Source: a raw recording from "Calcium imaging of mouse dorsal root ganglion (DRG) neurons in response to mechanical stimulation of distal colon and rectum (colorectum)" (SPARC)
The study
Colorectum, spinal nerves and attached T12 to S1 DRGs are kept alive ex vivo in Krebs solution at 32–34°C. The colorectum is stimulated by distension, mucosal shear or chemicals while one whole ganglion is filmed, to find which neurons respond and where they lie.

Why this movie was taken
It is one of many recordings across ganglia, mice and stimuli, not chosen for what it shows. L5 DRG, female, 21.7 weeks, zymosan group (treatment not detailed). Stimulus, judged from the file name: probably graded distension, 15 to 60 mmHg; onset times not recorded. VGLUT2 sensory neurons express GCaMP6f (brighter when calcium rises); only a small share serve the colon. Widefield. Top: fluorescence, reduced in size. Bottom: same field aligned, each spot's rise over baseline relative to its surroundings (black none, white 4%), lightly smoothed; field-wide changes are hidden, and movement, focus shifts, debris or dust can light it up. 175 frames, about 35 s (timed from this mouse's other recordings); one in 12 kept, so brief events may be missed. Scale unknown.

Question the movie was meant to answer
Do any neurons in this ganglion change calcium during the stimulus, and if so where and when?

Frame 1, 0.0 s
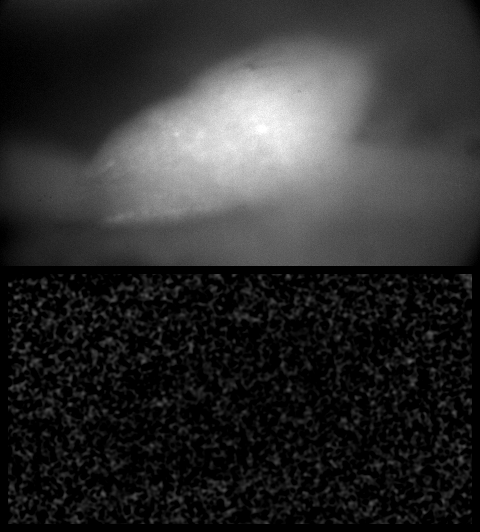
This L5 dorsal root ganglion houses the cell bodies of sensory neurons, each sending one axon branch to the periphery and another to the spinal cord. Stretching the colorectum opens mechanosensitive channels in afferent endings, and the resulting spikes travel up the spinal nerve. When they invade the soma, voltage-gated calcium channels open and GCaMP6f brightens, so the soma reports activity that began in the gut wall. The probable distension steps ask which VGLUT2 neurons are driven and at what pressure. In other mouse work, colorectal afferents concentrate in thoracolumbar and L6–S1 ganglia, so L5 should hold few, and a silent ganglion would be plausible. Intracolonic zymosan is known to sensitize these afferents, but the treatment here is not detailed.

At the start the ganglion appears to be at rest. It glows as a tapered body continuous with dimmer tissue, probably nerve or root, and the haze is resting GCaMP6f fluorescence plus autofluorescence from many overlapping somata. A few brighter spots, one near the middle, may be neurons with high indicator expression or resting calcium; brightness alone does not show firing. The change map holds only fine noise inside and outside the ganglion, with no soma-like rise.

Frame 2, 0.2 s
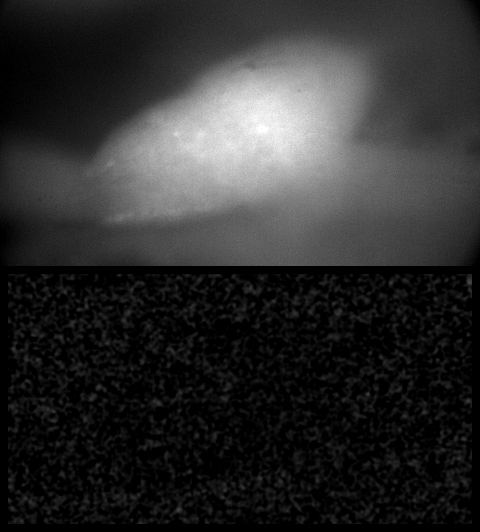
The ganglion's neurons stay quiet over these 0.2 s: no soma brightens against its neighbours, and the brighter cells, including the one near the middle, keep their place and relative intensity. GCaMP6f rises within tens to a couple of hundred milliseconds of a spike burst in other neurons, so a strongly driven cell could already have begun to show. Its absence suggests that no VGLUT2 neuron in focus was firing hard, though single spikes or deep somata could be lost in the widefield haze.

The change map's grain is fainter than before both over the ganglion and outside it, where there are no somata, so this is measurement noise and not a fall in calcium. Stimulus onset is unknown, so this quiet may simply be the rest before distension; it does not yet show that L5 lacks colonic responders.

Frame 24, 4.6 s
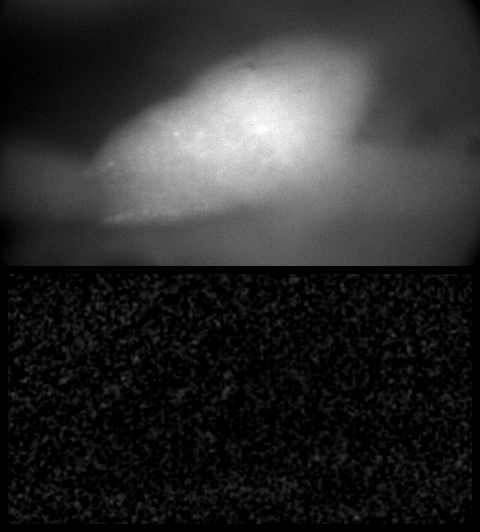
The L5 neurons remain at rest through the next 4.4 s. No soma brightens and stays bright against its neighbours. The faint flecks in the change map do not persist in one place, and they are no stronger over the ganglion than over tissue outside it. The brighter neurons near the middle keep their relative intensity and sharpness, so loss of focus is unlikely to be hiding a response.

This longer quiet says more than the first 0.2 s did. In DRG somata, trains above about 0.5 Hz make GCaMP6f transients summate, and even one spike takes 1–2 s to clear (PMC6513768). Sustained, strong firing in a well-focused VGLUT2 neuron is therefore unlikely, though isolated spikes could pass unseen. The tissue also stays still and the field keeps a steady brightness. In this ganglion's other recordings a small step in whole-field brightness appears about 5–6 s in and probably marks the stimulus, so the colon is probably not yet distended and this is a resting baseline.

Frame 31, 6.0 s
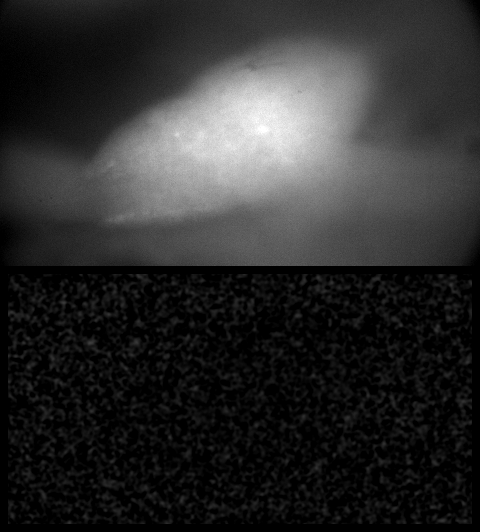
The L5 neurons show no calcium response as the first distension step probably begins. Between 5.6 and 6.0 s the whole field dims by about 2%, in the nerve and the tissue-free surround as well as the ganglion, so this is not a fall in GCaMP6f. Its cause is unknown, but it behaves like a stimulus marker: another distension recording of this ganglion dims four times for about 5 s each, and its shear recording dims once for about 22 s. Computer-controlled distension in this preparation uses 5 s steps of 15, 30, 45 and 60 mmHg (PMC6513768).

The bright neurons near the middle keep their standing among their neighbours, and no soma develops a lasting rise in the first moments of the step. A few faint patches before 5.2 s are barely above the grain and precede the dimming. The ganglion hardly moves, as would be expected if this first pressure is low and tugs little on the nerve. Any slowly recruited afferent still has most of the step in which to fire.

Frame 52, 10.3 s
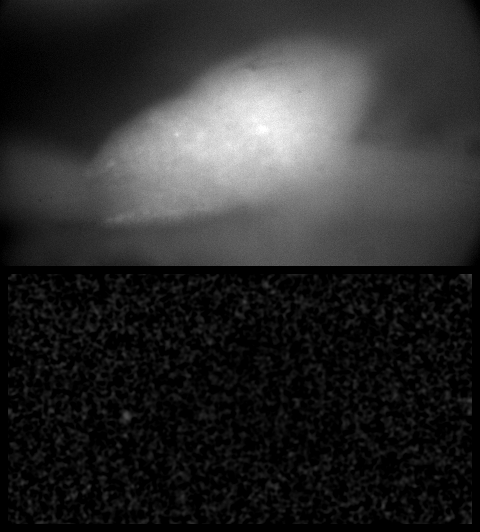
One neuron near the tapered end of the L5 ganglion has probably begun to fire, the first candidate response here. A compact, soma-like rise, absent at 9.5 s, appears at 9.7 s and holds its place at 10.3 s. It is only about 1% over baseline after smoothing, but clearly above the grain. In the fluorescence itself, measured against nearby tissue, it forms two short peaks at about 9.7 and 10.3 s, as if two spikes or small groups of spikes invaded the soma. GCaMP6f dilution by haze from neighbouring cells may keep the rise small.

The ganglion stays still and the field's brightness steady as the spot appears, so movement is an unlikely cause. The other neurons stay quiet, as expected if few L5 cells serve the colon.

The cell begins almost 4 s into the probable first distension step, which is late for an afferent that senses the stretch itself. Delayed recruitment as the wall yields is possible, but spontaneous firing fits at least as well.

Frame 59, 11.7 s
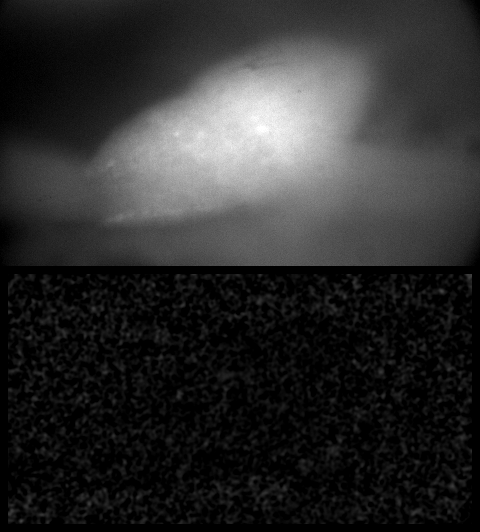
The candidate neuron near the tapered end has returned to baseline, so its calcium rise was a brief transient rather than sustained firing. The rise holds through 10.5 s, weakens at 10.7 s and is lost in the grain by 10.9 s, about 1–2 s in all. A small peak and quick fall fit a few spikes that then stopped, with pumps and buffers clearing the calcium; a single spike's GCaMP6f signal in these somata clears in 1–2 s (PMC6513768).

The whole field brightens back at about 10.4 s, probably the end of the first distension step, roughly 4.5 s after it began. The cell's calcium falls just afterwards. Release of the stretch could have stopped its firing, but a short spontaneous burst would end as quickly. The spot had appeared some 0.8 s before this change, while the tissue was still, so movement does not explain its origin.

No other neuron shows a lasting rise during or after the step, so this pressure, presumably the lowest, drives no coordinated L5 response.

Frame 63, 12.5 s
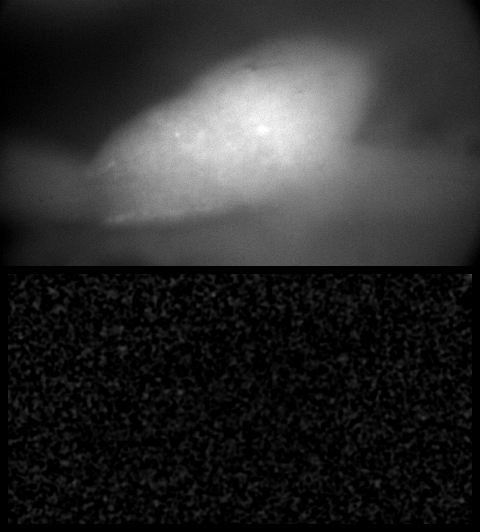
The L5 neurons stay quiet as a second distension step probably begins. The whole field dims again by about 2% between 12.1 and 12.5 s, and the ganglion is displaced slightly more than in the first step, as a higher pressure tugging on the nerve would do. The candidate near the tapered end does not fire: its soma stays at baseline across this onset. If distension had caused its earlier burst, a stronger stretch should recruit it again, though that burst came late in its step and there has been little time yet.

One faint point persists from 11.7 to 12.5 s, close to a small bright neuron between the tapered end and the ganglion's middle. It is barely above the grain, does not grow, and was already there before the dimming. Slight movement of a bright soma would produce it, and it gives no good evidence of firing. No soma is recruited at the onset.

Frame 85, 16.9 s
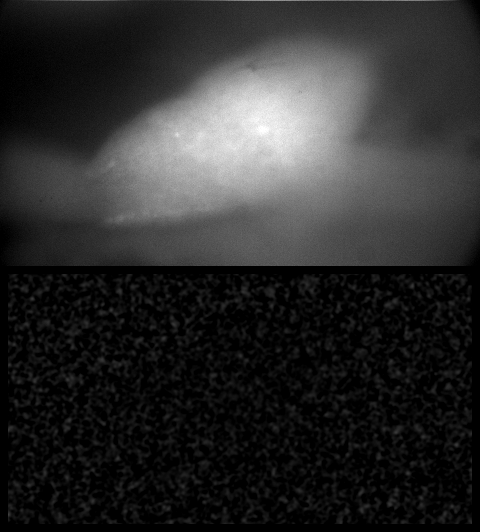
The L5 neurons remain at rest through almost the whole of the probable second distension step. No soma shows a lasting calcium rise, and the candidate near the tapered end does not fire again. The faint point beside the small bright neuron is lost in the grain, although that neuron is still sharply resolved, so it gives no support for steady low-level firing.

The clearest change lies well outside the ganglion in the dark surround, where there are no somata. One or two small specks appear at about 15.1 s and move toward the ganglion's upper margin, fading by 16.5 s. A soma would stay in place, so this is drifting debris.

High-threshold muscular afferents, the only colonic class found in L5 in earlier work, respond from 30 mmHg upward (PMC6513768). If the steps rise from 15 mmHg, this second one should have reached that threshold, so either no such neuron lies in focus here or its firing is too sparse to see.

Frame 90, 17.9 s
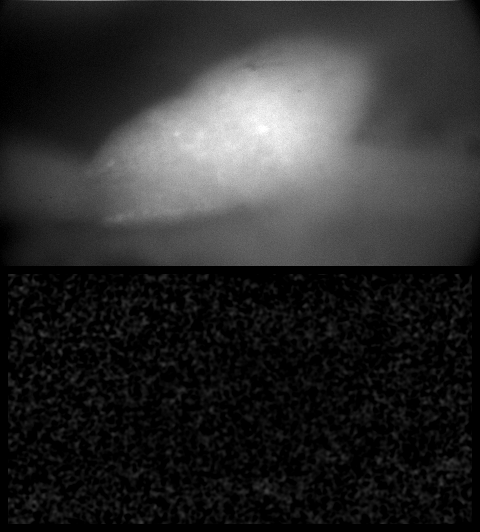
The L5 neurons stay at rest as the second distension step probably ends. The whole field brightens by about 2% at 16.9–17.1 s and the ganglion slips back toward its earlier position, as it would when pressure on the colon is released. No soma gains calcium at this off-transition, and the candidate near the tapered end remains at baseline.

A faint, diffuse patch lies just beyond the ganglion's lower margin from about 17.1 s and is still present at 17.9 s. It has no compact, soma-like outline. Axons there could carry spikes, but they would be expected to give a weak GCaMP6f signal, and no soma brightens with them. It appears together with the return movement, so shifted out-of-focus light at that edge is the likelier cause.

The ganglion has now been through two probable steps with only one small, poorly timed calcium event, so drive at these pressures is weak or absent in the neurons in view.

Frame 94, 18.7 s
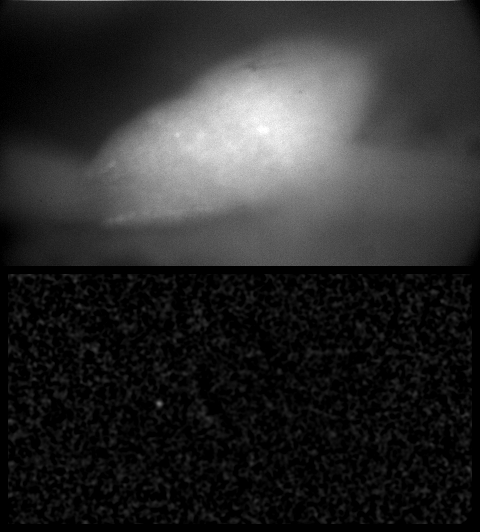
One neuron in the tapered half of the L5 ganglion probably begins to fire just as a third distension step starts. A compact, soma-sized rise appears at 18.7 s, toward the tapered end from the small bright neuron, where nothing stood out at 18.5 s. Over the same 0.2 s the whole field dims by about 2% and the ganglion starts to shift, the signs that marked the two earlier steps. The rise is about 1–2% over baseline. An onset this fast suits a short spike burst opening somatic calcium channels, with GCaMP6f dilution by haze keeping it small.

The timing is what a pressure-sensitive afferent would show, and its silence in the two earlier, presumably lower, steps would fit a high threshold. The same tissue shift is also a reason for care: faint patchiness appears beside the bright neuron nearby, as expected from movement, and a moving soma can mimic a rise. The spot is more compact and stronger than that patchiness. Persistence in place, followed by decay over seconds, would favour firing. No other soma rises with it.

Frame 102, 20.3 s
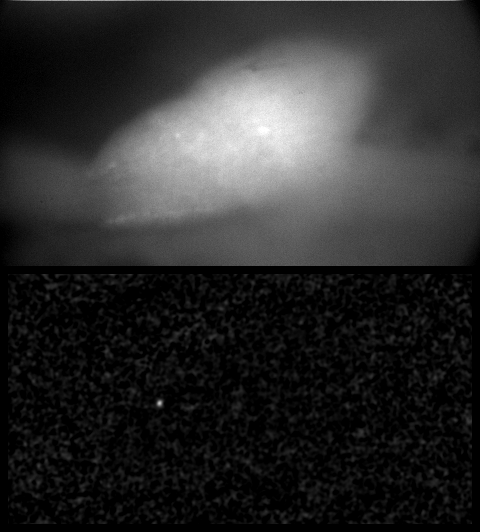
This neuron in the tapered half of the L5 ganglion has very probably fired a burst of spikes, making it the strongest candidate responder so far. Its calcium climbs from 18.7 s to roughly 4% over baseline by 19.3–19.5 s, stays near that level until 19.7 s, then declines but remains raised at 20.3 s. A climb over about 0.8 s suggests several spikes adding calcium faster than it is cleared. The slower fall fits firing that has stopped or slowed while pumps and buffers remove calcium from the soma.

The signal stays compact and in one place, and it falls while the tissue remains displaced, so the displacement did not create it. The patchiness beside the nearby bright neuron also fades as this cell peaks.

The field stays dimmed, so the third distension step is probably still being held. A burst at its onset that wanes under held pressure is what an adapting colonic afferent would give. No other soma joins it, and a chance burst at that moment remains possible.

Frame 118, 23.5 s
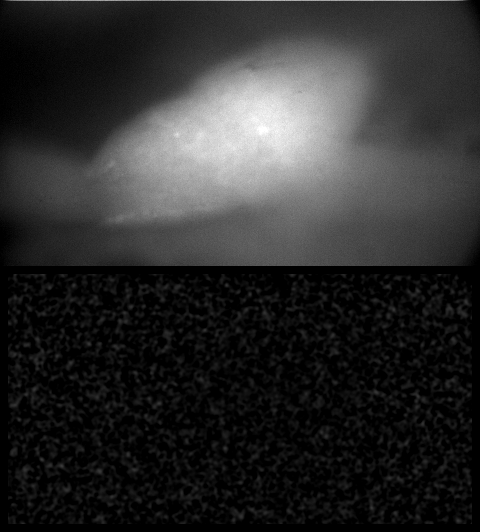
The active neuron in the tapered half of the L5 ganglion clears its calcium while the third distension step is probably still held. Its GCaMP6f signal falls steadily from 20.3 s, is at half its peak by about 21.2 s, is only just above the grain at 21.9–22.9 s, and is barely or no longer detectable at 23.5 s. A single spike's signal in these somata usually clears within 1–2 s (PMC6513768). The whole fall takes about 4 s from the peak, so a few later spikes at a dwindling rate probably prolonged it, on top of slow extrusion and uptake. No second bump marks another sizeable burst.

The decay is complete or nearly so before the field brightens again at about 23.5 s, which probably marks the release of pressure. The neuron therefore did not hold its firing to the end of the step. A strong onset and fading discharge would fit an adapting colonic afferent, although a spontaneous burst of the same shape cannot be excluded.

No other soma is recruited during this step.

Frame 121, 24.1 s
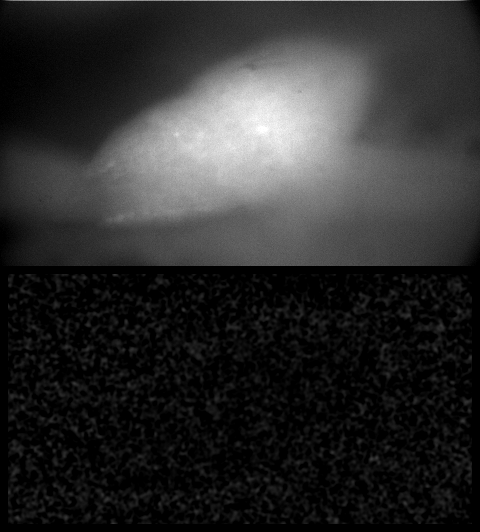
The L5 neurons are at rest in the gap after the third distension step. The field finishes brightening by about 23.7 s, probably as pressure is released, and the ganglion moves back. The neuron that fired at the step's onset stays at or near baseline, so it shows no discharge when the stretch is removed. No other soma gains a lasting GCaMP6f signal. A very faint, diffuse patch at 24.1 s sits at about the ganglion's upper margin and has no soma-like outline; the returning tissue moving that steep edge explains it better than spiking.

With pressure apparently off, this brief quiet is expected and says nothing against the cell being a colonic afferent. The useful test is a further, higher step: a high-threshold afferent excited by the third pressure should be driven again by a stronger one.

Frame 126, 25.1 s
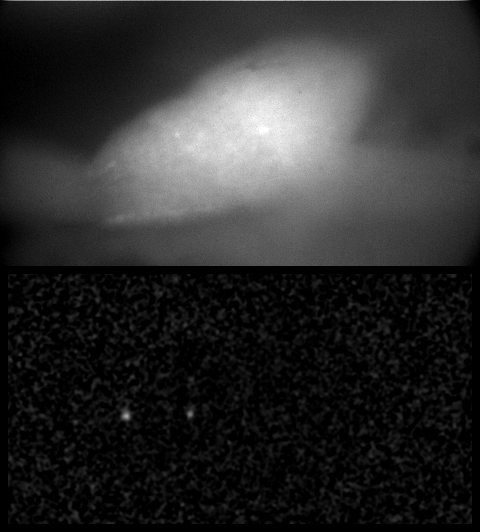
Two neurons in the tapered half of the L5 ganglion have probably begun to fire almost together. Neither stands out at 24.5 s; both appear faintly at 24.7 s and stay in place. The one nearer the tapered end climbs to about 2.5% over baseline by 25.1 s, as if repeated spikes were adding calcium faster than it is cleared. The other, close to the small bright neuron, grows less, to about 2%.

The cell nearer the tapered end sits exactly where the candidate of 9.7–10.7 s lay, so it is very probably the same neuron firing again. That makes the earlier event more credible. Neither of the pair is the cell that fired near 19 s, which lies between them.

The whole field dims again between 24.9 and 25.1 s, probably the start of a fourth distension step. Both cells had begun at least 0.2 s earlier, while the field was bright and the tissue still. That argues against movement, and it also argues against this pressure step as their trigger, unless pressure began to build before the dimming. Their shared start still suggests a common input, but coincidence remains possible.

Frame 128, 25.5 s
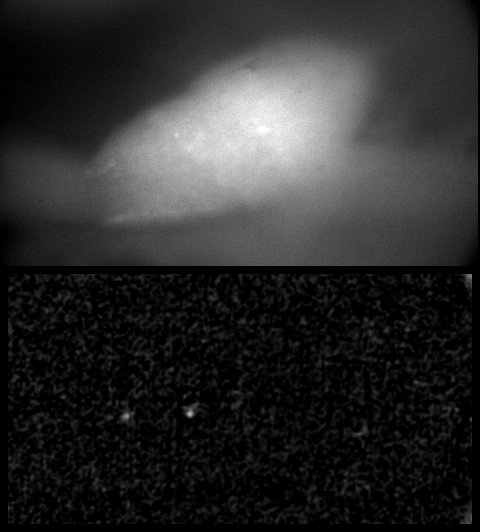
The two neurons in the tapered half of the L5 ganglion diverge as the fourth distension step probably takes hold. The one nearer the tapered end peaks at about 25.3 s and is falling by 25.5 s, as if it had stopped or slowed its firing and clearance now outpaced calcium entry. The other climbs from about 2% to roughly 3% over baseline, as if it were still spiking or had been driven harder once the pressure rose. Separate time courses after a shared onset could reflect one cell adapting faster than the other.

The tissue is tugged hard here: the recorded field has evidently been shifted to follow it, leaving a blank strip along its edge. Marks that stay fixed to the optics then seem to move, so the crescent beyond the ganglion's blunt end and the faint spur on the second cell are probably dust, not cells. The spur adds little to that cell's compact core, which was rising before the shift.

The neuron that fired at the previous step's onset stays silent. A high-threshold afferent should respond again to a stronger stretch, so its silence weakens the case that distension drove it.

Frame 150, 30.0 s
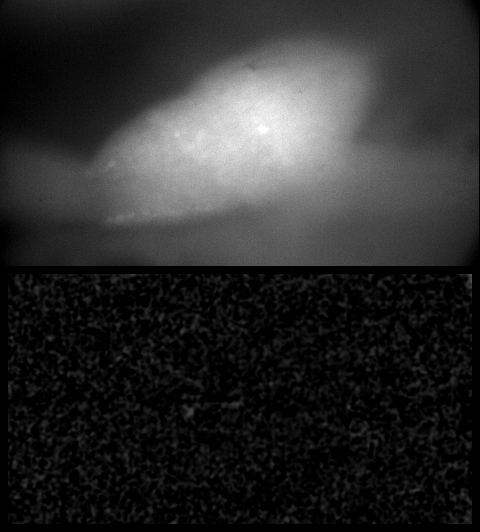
The two active neurons in the tapered half of the L5 ganglion part company during the probable fourth distension step. The one nearer the tapered end clears its calcium quickly, close to baseline by 26.4 s and lost in the grain by 27.0 s. The other stays near 3% over baseline until about 26.6 s, falls to about half that by 27.5 s, and then rises again twice, at about 28.0 s and more weakly near 29.4 s, before ending near 1% at 30.0 s. The faint spur on it and the dust crescents elsewhere stay level through these rebounds, so they probably report further spikes and not movement.

This cell therefore seems to fire intermittently through almost the whole step, its somatic calcium recharged before pumps and mitochondria can clear it. Irregular firing at a low rate is typical of colorectal afferents near threshold, which give only a few spikes over seconds (PMC6513768). Its activity could follow held distension, but it began just before the step, so continuing spontaneous firing remains possible. Part of the residual signal at 30.0 s is the spur. No further neuron joins them.

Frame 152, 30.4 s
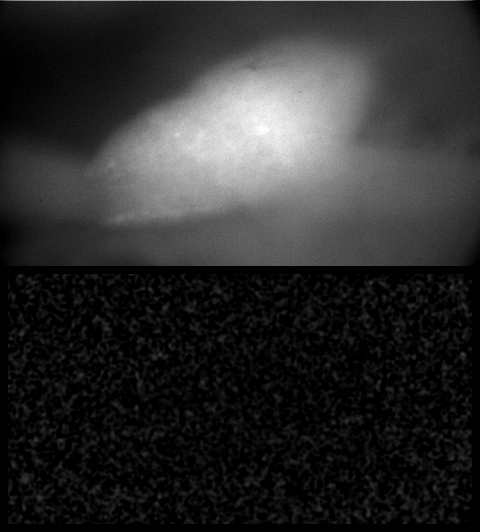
The second active neuron, beside the small bright neuron in the tapered half, fades to near baseline as the fourth distension step probably ends. The whole field brightens by about 2% between 30.0 and 30.4 s and the ganglion returns toward its resting position. The cell's GCaMP6f signal is faint at 30.0 s, fainter at 30.2 s and close to the grain at 30.4 s. Nothing suggests a new burst, so it is probably finishing its calcium clearance after its last spikes.

Clearance alone does not explain this last step. The faint spur and the dust crescents vanish at the same moment as the tissue returns, so some of the 1% at 30.0 s was movement and the remaining calcium was smaller.

The cell's calcium thus stayed raised through nearly all of the step and was gone at its release. That is the pattern expected of an afferent signalling held distension, but its early start and the movement at release leave this a possibility only.

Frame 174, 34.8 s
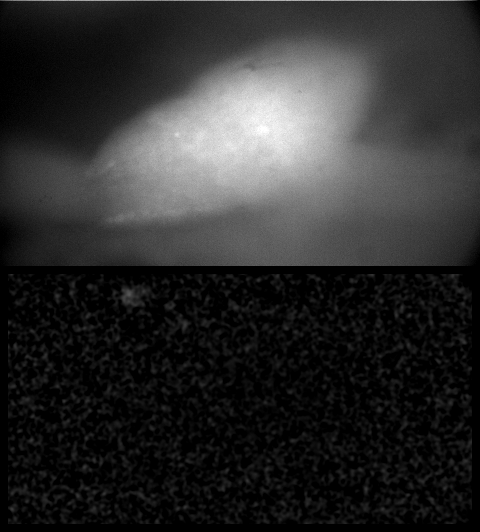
The L5 neurons stay at rest for the last 4.4 s, with the stimulus probably over: no soma in the tapered half fires again, and the bright cells near the middle keep their standing. The only new changes lie outside the ganglion, in the dark surround beyond its upper margin, where there are no somata. Small specks appear there from about 33.0 s, change place between moments, and by 34.6–34.8 s include a broader, diffuse spot. Somata would stay put, so this is debris drifting in the bath, like the specks at 15.1–16.5 s.

Across the recording the field dims four times, at about 5.6–10.4, 12.3–17.0, 18.6–23.5 and 25.0–30.1 s, probably the four pressure steps. The burst near 19 s starts with the third but does not recur in the fourth. The neuron nearest the tapered end fired twice, late in the first step and just before the fourth. The third cell started with it and stayed active through the fourth step. Few neurons were active, as expected if L5 carries little colonic input, and their timing does not firmly tie any of them to distension.

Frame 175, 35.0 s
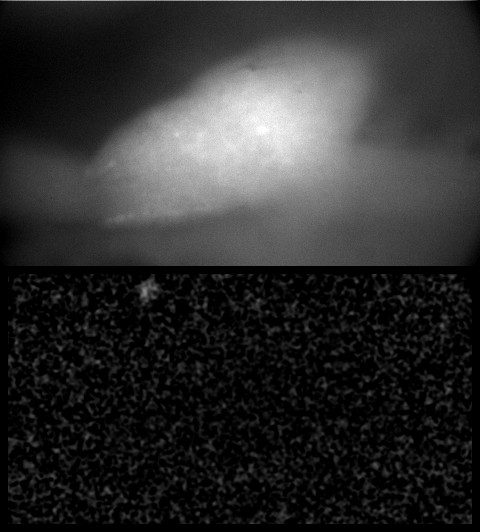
The L5 neurons end the recording at rest: over these last 0.2 s no soma brightens against its neighbours, and the cells that were active near 19 s and from 24.7 s stay at baseline. The grain of the change map is stronger, but equally so over the ganglion and over surroundings without somata, so it is measurement noise and not a calcium rise.

The spot beyond the ganglion's upper margin has moved by about its own width and is more compact and slightly brighter. A neuron's soma stays put while its GCaMP6f changes, so this displacement strongly supports debris drifting in the bath.

The active neurons differ in that their signals held one place while rising and decaying, most clearly near 19 s. That supports brief firing in a few L5 cells, but not that the colon drove it.

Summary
Stretch of the colorectum can open mechanosensitive channels in afferent endings. Spikes then reach somata in the ganglion, where calcium enters and brightens GCaMP6f. Most resolved L5 neurons stayed at rest throughout. The whole field dimmed by about 2% four times, at about 5.6–10.4, 12.3–17.0, 18.6–23.5 and 25.0–30.1 s, and the ganglion was tugged further in the later steps than in the first. Another distension recording of this ganglion shows the same four periods and its shear recording one long one, so they probably mark four pressure steps of about 5 s. Three neurons in the tapered half became active. The one nearest the tapered end fired weakly at 9.7–10.7 s and again from 24.7 s to about 27 s. A second fired from 18.7 s, reached about 4% over baseline by 19.5 s and cleared by about 23.5 s. A third rose at 24.7 s, reached about 3%, rebounded near 28.0 and 29.4 s and faded by about 30.4 s. No soma then responded through 35.0 s. Moving spots outside the ganglion near 15 s and after 33 s were drifting debris.

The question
Largely answered for where and when: at least three neurons changed calcium, all in the tapered half, at the times above, against quiet at 0.0–5 s and after 30.4 s. Whether distension drove them remains open. The 18.7 s burst starts within 0.2 s of the third step, as a driven afferent would, but that cell is silent in the fourth, presumably stronger step. The neuron nearest the tapered end repeats, but late in the first step and just before the fourth, which fits spontaneous firing better. The third stays active through the fourth step but starts at least 0.2 s before it. The steps are inferred from brightness and movement, and pressures are not recorded. Brief, deep or field-wide responses could be missed, so this is no reliable count of responders.

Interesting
1. One neuron fires exactly at the onset of the third step and adapts while it is probably held. All seven L5 colonic afferents found in earlier work were high-threshold, responding from 30 mmHg (PMC6513768), so silence in two lower steps could fit, but silence in the fourth does not. Confidence is good for firing, low for colonic drive. Repeating the same pressure several times, with logged pressure, would test it.

2. Two separated neurons began within about 0.2 s of each other, just before the fourth step. One cleared within about 2 s; the other seems to have kept firing intermittently until the step ended. They may share an input, or pressure may have begun to rise before the field dimmed. Confidence is moderate for the shared onset, low for the cause. All frames with a pressure trace would settle the order; antidromic trains of matched spike number would compare clearance.

3. Bursts without stimulus timing occur in this ganglion. Another of its distension recordings shows a different neuron, toward the blunt end from these, starting late in the second step and outlasting it; a soma at the same place fires about 10 s into mucosal shear. Confidence is moderate that spontaneous activity contributes. A recording with no stimulus, and one with the nerve to the colon blocked, would measure it.

